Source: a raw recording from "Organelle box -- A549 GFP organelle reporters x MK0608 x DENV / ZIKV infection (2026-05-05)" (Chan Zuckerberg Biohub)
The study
Live A549 human lung adenocarcinoma cells carry one GFP organelle marker and one mCherry virus reporter. Wells combine dengue (DENV), Zika (ZIKV) or no infection with MK-0608, an inhibitor of viral genome replication, or its solvent DMSO.

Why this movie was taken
It is one of 16 fields of well C2, the uninfected, DMSO-treated control; nobody chose it for what it shows. Fields of a well may overlap and are not independent replicates. Top left: GFP-TOMM20, marking the mitochondrial outer membrane. Top right: label-free phase, one plane. Bottom left: mCherry pAL40, a DENV infection sensor; from general knowledge, such sensors are anchored in the endoplasmic reticulum and enter the nucleus once cut by the viral protease. Bottom right: merge, GFP green, mCherry magenta. Spinning-disk confocal, 0.353 µm per pixel; four frames, at 0, 6, 12 and 18 h after the first. Cells can move, divide or detach unseen between frames. GFP is a maximum projection that may miss part of the cells' depth. Gamma is 0.7, the brightest parts can saturate, and bleaching, drift and focus are uncorrected.

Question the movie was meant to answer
Without virus or antiviral, what do the mitochondria, the sensor signal and the cells look like over 18 h, and does anything change?

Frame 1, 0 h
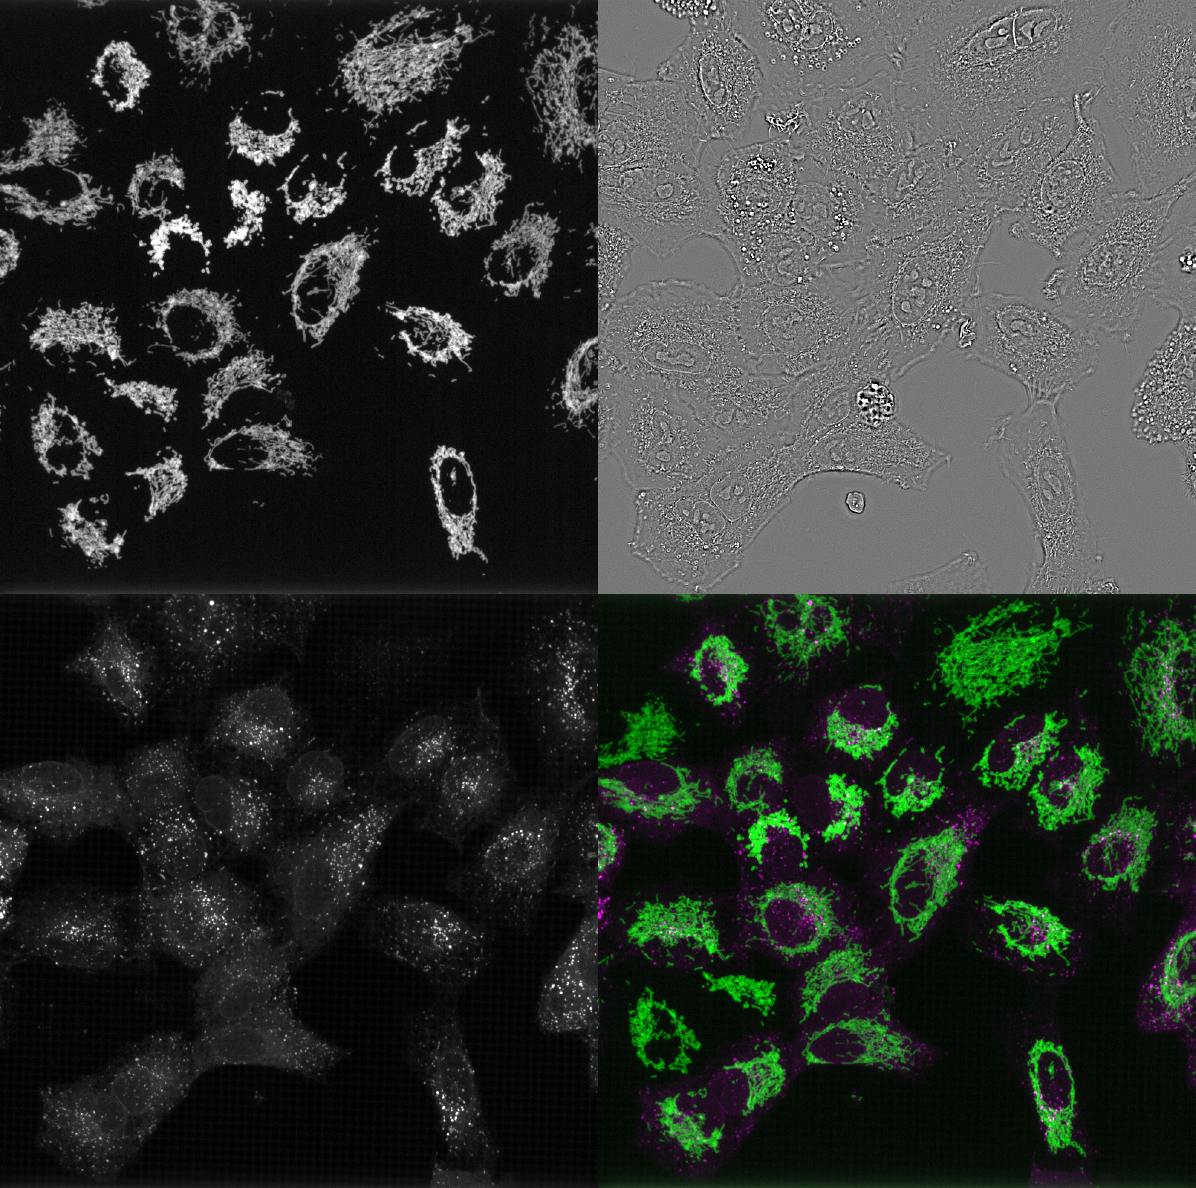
These A549 cells, a lung adenocarcinoma line, are in an ordinary adherent state: most are spread flat in loose sheets with open gaps, and their nuclei show distinct nucleoli in phase. GFP-TOMM20, a subunit of the import receptor on the mitochondrial outer membrane, outlines an organelle that constantly fuses, divides and moves along microtubules. Its form already differs between neighbours: one large cell, with two nuclei pressed together, holds long, separate filaments reaching outward, while several others pack theirs into dense rings or caps beside the nucleus, where overlap in the projection hides whether the tubules are joined or fragmented. A second cell near it also has paired nuclei, so some cells had probably failed to divide, or fused, before filming.

The pAL40 sensor should stay tethered to the ER without viral protease. It gives a dim haze with faint nuclear rims, but several small cells also show a smooth nuclear signal clearly above their thin outer cytoplasm, though usually no stronger than the thick cytoplasm beside the nucleus. With no virus, this is baseline: ER around the nucleus, or some uncleaved or degraded sensor inside it. The many bright puncta, often near the nucleus, may be sensor in lysosomes, where mCherry keeps its fluorescence (PMC3931630), or aggregates; no marker here decides. A few cells show almost no sensor and could not report cleavage.

Some cells carry refractile vesicles or droplets, and one rounded, granular body is probably a dying cell. Such variety exists without virus or drug.

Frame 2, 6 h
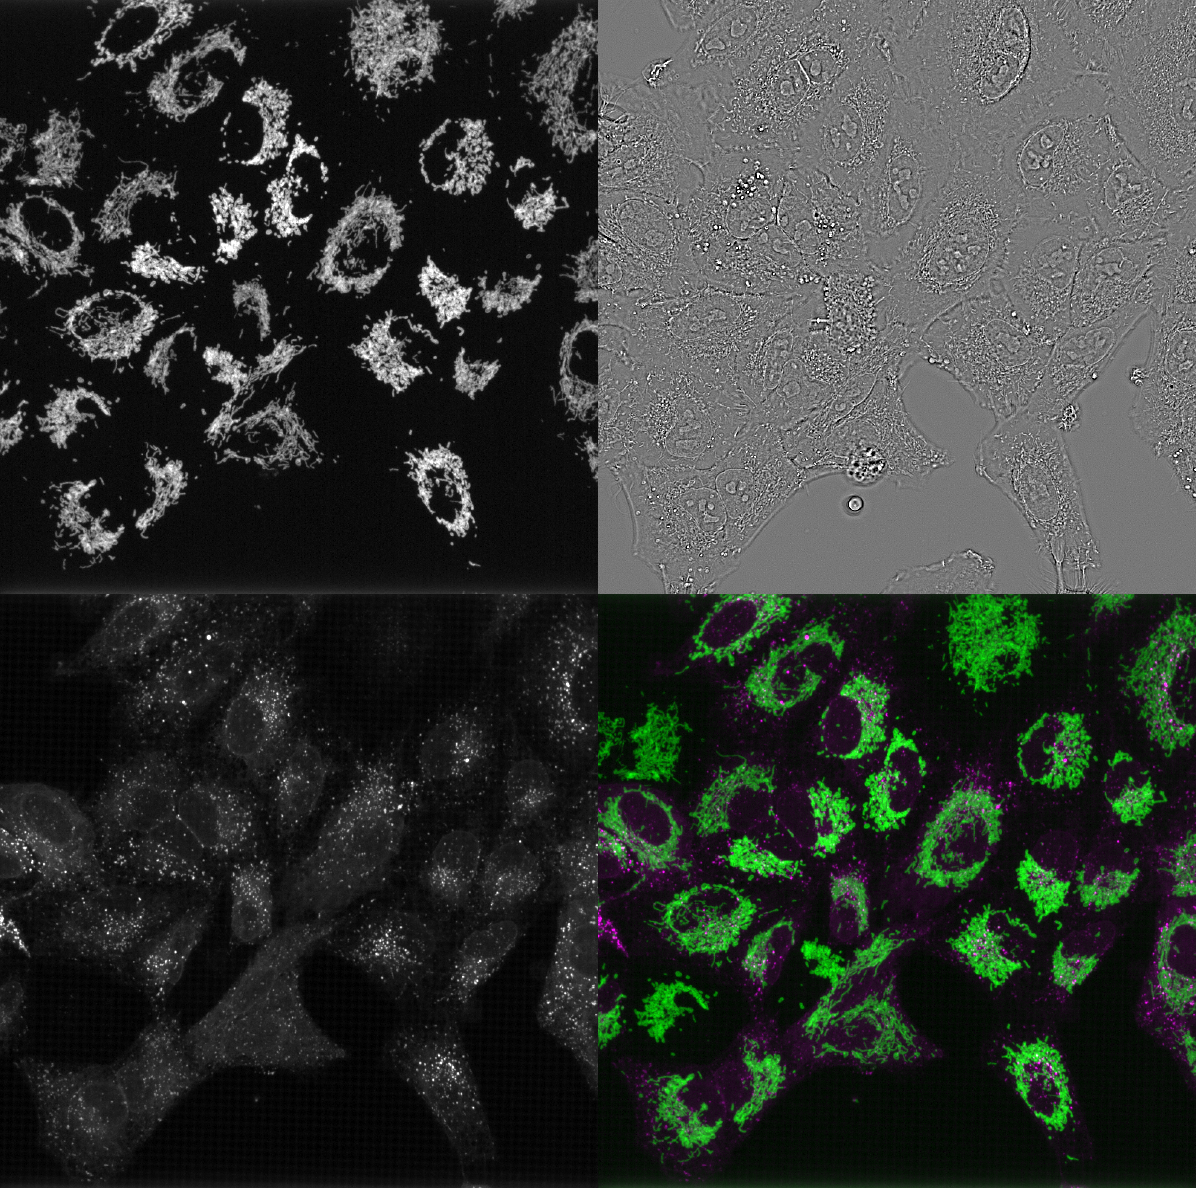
The uninfected cells have crawled and respread over these 6 h, closing most of the gaps inside the sheet and raising cover from about 81 to 87% of the field, and division has probably added cells. Where four cells lay beside those gaps, six now stand; two of them share a straight border and carry matching mitochondrial caps. A ring-shaped cell with dim TOMM20 and a bright sensor has also given way to two narrow cells of similar TOMM20 brightness, each with less than half of its mitochondrial area, as daughters would have. No mitosis was caught, so migration could explain part of this.

Mitochondria have changed with cell shape. The large binucleate cell, recognisable by its two nuclei and lack of sensor, now holds a rounder mesh instead of an elongated field of filaments, although the field edge cuts it off. At the sheet's lower edge, two cells that already lay together have drawn out side by side: one is triangular, and tubules run lengthwise along its slender neighbour, probably following microtubules.

One of the narrow cells, in the crowded centre, is thick and granular, as a recently divided or squeezed cell would be. The presumed dead body persists, shifted along the sheet's edge.

Sensor puncta remain, and some nuclei again rise above their thin outer cytoplasm without clearly exceeding the thicker cytoplasm beside them. Without virus, this is the same baseline as before and does not indicate cleavage.

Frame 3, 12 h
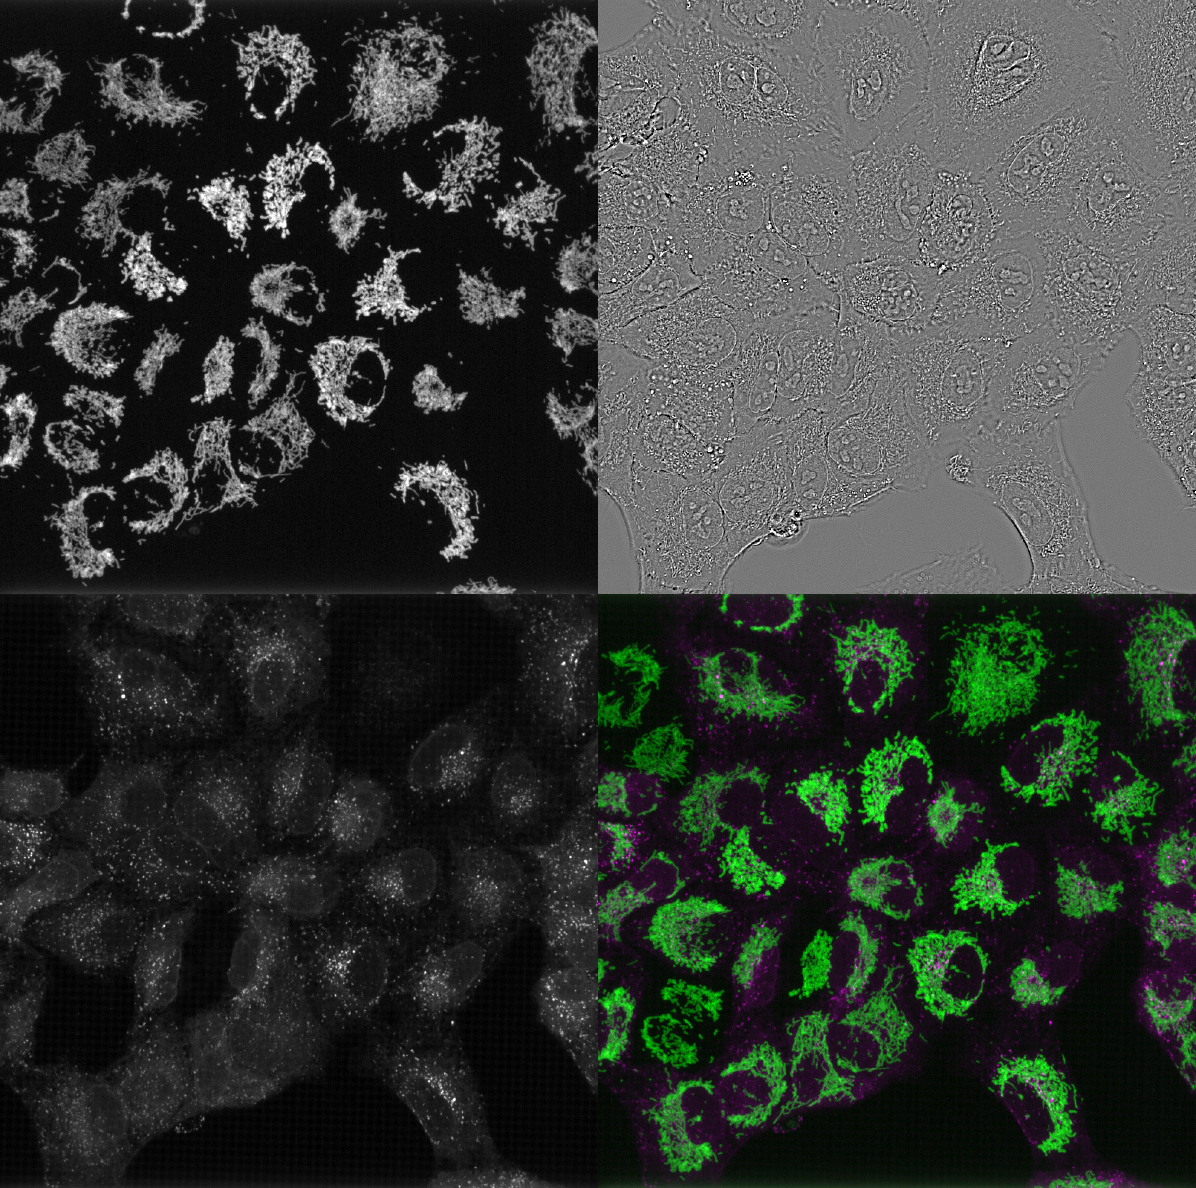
The uninfected sheet is still growing denser, with about 90% of the field now covered, and division is a likely contributor beside migration. Among the cells that almost lack sensor, one mitochondrial ring has become two smaller groups lying side by side, in a dark patch with two granular cells meeting at a sharp border. The large oval cell in the centre is also gone. Two smaller, granular cells with TOMM20 and sensor levels like its own flank its place, though one could be the narrow granular cell displaced. No mitosis was caught, so neighbours moving in remain possible. At the lower edge the triangular cell and its slender neighbour have instead only reshaped into two broader, adjoining cells with fine tubular mitochondria. Cells have also filled the upper part of the cleft in the sheet's lower edge.

The large sensor-poor cell keeps its two nuclei, now beside one another, and sends filaments outward from a dense mesh, so its rounder form at 6 h did not lead to lasting collapse. Its neighbours keep caps and arcs beside their nuclei, without general fragmentation.

Sensor puncta cluster on the same side as these caps in several cells, probably near the microtubule-organising centre. They are as numerous as before for the area covered but dimmer, which bleaching could explain. Nuclear rims and the modest nuclear signal persist at the earlier level: still no sign of cleavage.

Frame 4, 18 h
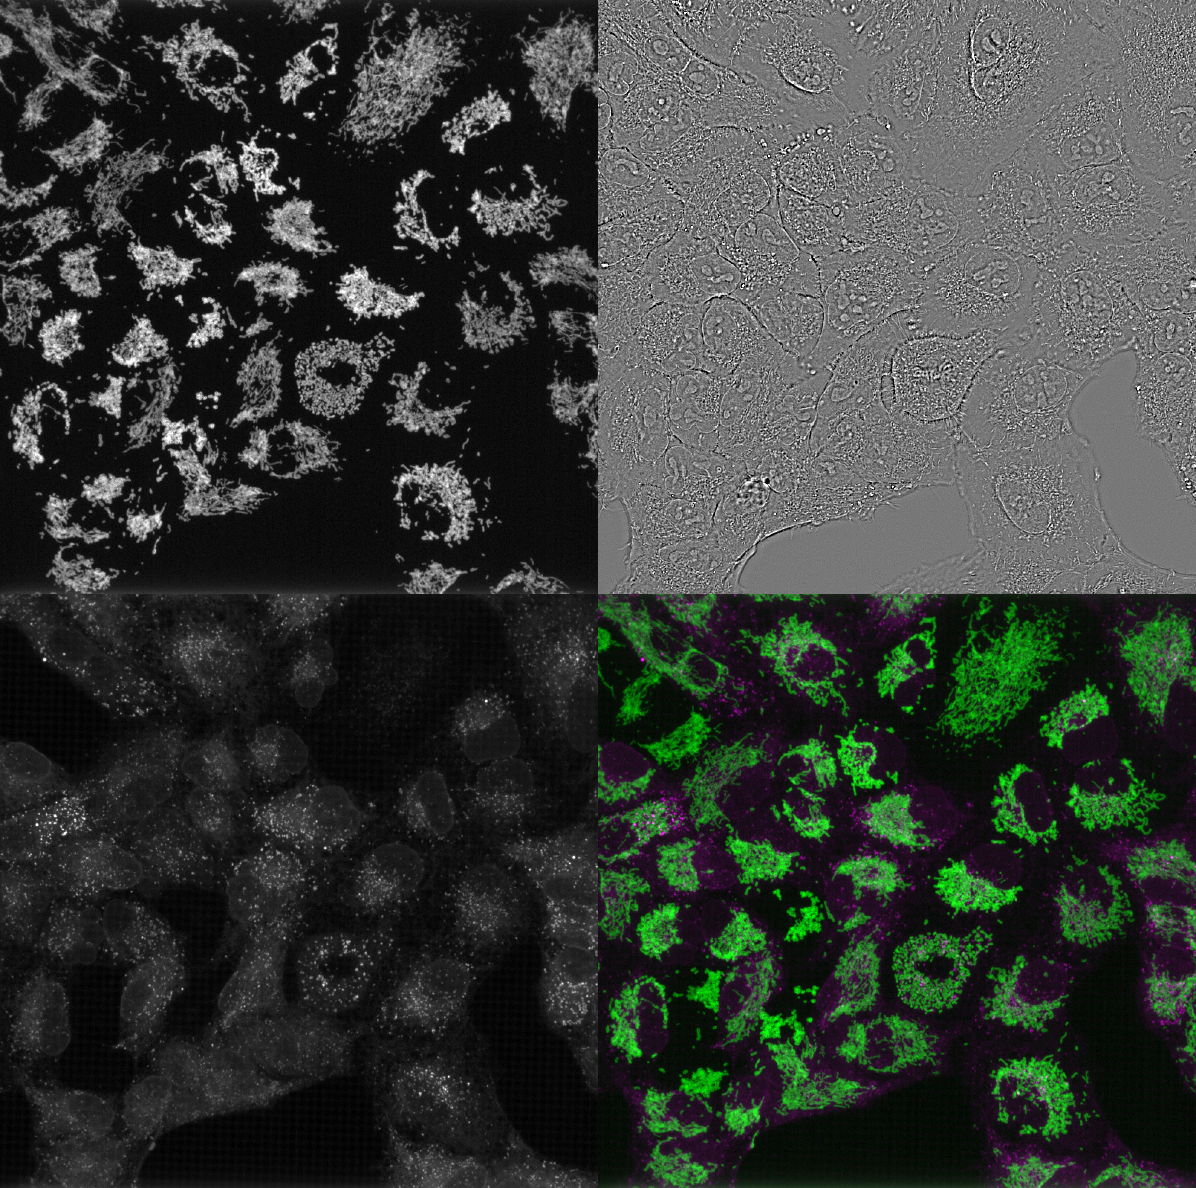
One uninfected cell has probably been caught in mitosis, the most direct support for division helping to fill this sheet. In the lower centre, where a cell had a mitochondrial cap and thin ring, a partly rounded cell trailing retraction fibres now has its mitochondria as short, separate pieces around a clear core. Phase shows a bar-like structure there, roughly 15 µm long, and no clear nucleoli, suggesting condensed chromosomes at or near metaphase. Sensor puncta also avoid the core, its haze is low there, and the nuclear rim is gone. In other dividing cells, Cdk1/cyclin B phosphorylates Drp1 and mitochondria fragment for inheritance (PMC7998912). With no DNA marker, the stage remains uncertain. Elsewhere two small, granular cells meet along a straight border, each with a half-ring of mitochondria, and are probably recent daughters.

Most neighbours keep tubules, though several small, crowded cells hold compact clumps. A few small cells have lobed or multiple rounded nuclear profiles, which could follow faulty division. The large binucleate, sensor-poor cell has stretched to about 55 µm, aligning its filaments. Cells have also spread further into the lower cleft, bringing cover to about 93%.

In the sensor channel, smooth nuclei still rise above thin outer cytoplasm, but no more than in earlier frames. The signal is therefore a standing baseline without viral protease, and weak nuclear haze alone cannot indicate infection. Puncta are only slightly dimmer than at 12 h, continuing a gradual decline that may reflect bleaching or focus.

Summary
These uninfected A549 cells fill their substrate while reshaping their mitochondria to suit changing cell forms. Cover rises from about 81% of the field at 0 h to 87, 90 and 93%. Gaps inside the sheet mostly close by 6 h, and by 18 h mainly lower clefts remain, among more, smaller cells. Migration contributes; division probably does too. At several places one cell is replaced by two smaller ones with matching marker levels (6 and 12 h), and a probably mitotic cell and a daughter-like pair appear at 18 h.

TOMM20 shows mitochondria as filaments, rings or caps beside nuclei, probably arranged along microtubules. The large, binucleate, sensor-poor cell goes from elongated filaments (0 h) to a rounder mesh cut by the field edge (6 h), then sends filaments out (12 h) and stretches again (18 h). Short, separate mitochondria surround the clear core of the presumed mitotic cell.

The pAL40 sensor, expected to be ER-anchored, gives haze, nuclear rims and puncta throughout, plus a smooth nuclear signal above thin outer cytoplasm in some cells from 0 h on. One presumed dead, granular body persists, but widespread death is absent.

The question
Partly answered. All four frames show healthy-looking cells with varied, mostly tubular mitochondria and a dim, punctate sensor signal. The baseline does change: the sheet becomes denser and its small, crowded cells hold compact mitochondria. The nuclear sensor signal does not trend; in sampled cells it was about two to three times the outer cytoplasm in every frame, and usually no brighter than the thick cytoplasm beside the nucleus. ER around the nucleus, cell thickness or stray sensor could explain it, so weak nuclear haze should not be scored as infection. Puncta dim steadily without becoming sparser, as they also do in other fields of this well and in one uninfected MK-0608 field, so the cause is probably shared, such as bleaching. Six-hour gaps hide divisions and individual histories, and without untreated or infected wells this cannot show DMSO's own effect or how strongly a truly cut sensor would appear.

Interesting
1. The presumed mitotic cell (18 h) has short mitochondria and sensor puncta arranged around a clear core. This could reflect mitotic fission and exclusion of organelles from the spindle region. Mitosis is likely; its stage and the mechanism are uncertain. Imaging every few minutes with a DNA dye, with and without Drp1 inhibition, would test it.

2. The large sensor-poor cell reorganises its mitochondria as its shape changes, while its two nuclei turn. Spreading and microtubule rearrangement could drive this without stress. Its paired nuclei make continuous identity likely; the apparent compaction at 6 h is uncertain because the cell meets the field edge, and the cause is speculative. Faster imaging with a tubulin marker and membrane-potential dye, plus micropatterns imposing shape, would separate these causes.

3. Sensor-poor cells occupy patches at lower left, dark in the sensor channel from 0 h although TOMM20 shows cells there. Their mitochondrial groups increase from two at 0 and 6 h to three at 12 h and at least four at 18 h. They may be relatives multiplying after a reporter was silenced or lost, or cells that gathered by chance. Low signal is clear; relatedness is a guess that the rising number favours. Lineage tracking and sorting, then reporter DNA and RNA measurements, would test this. Such cells could hide infection.

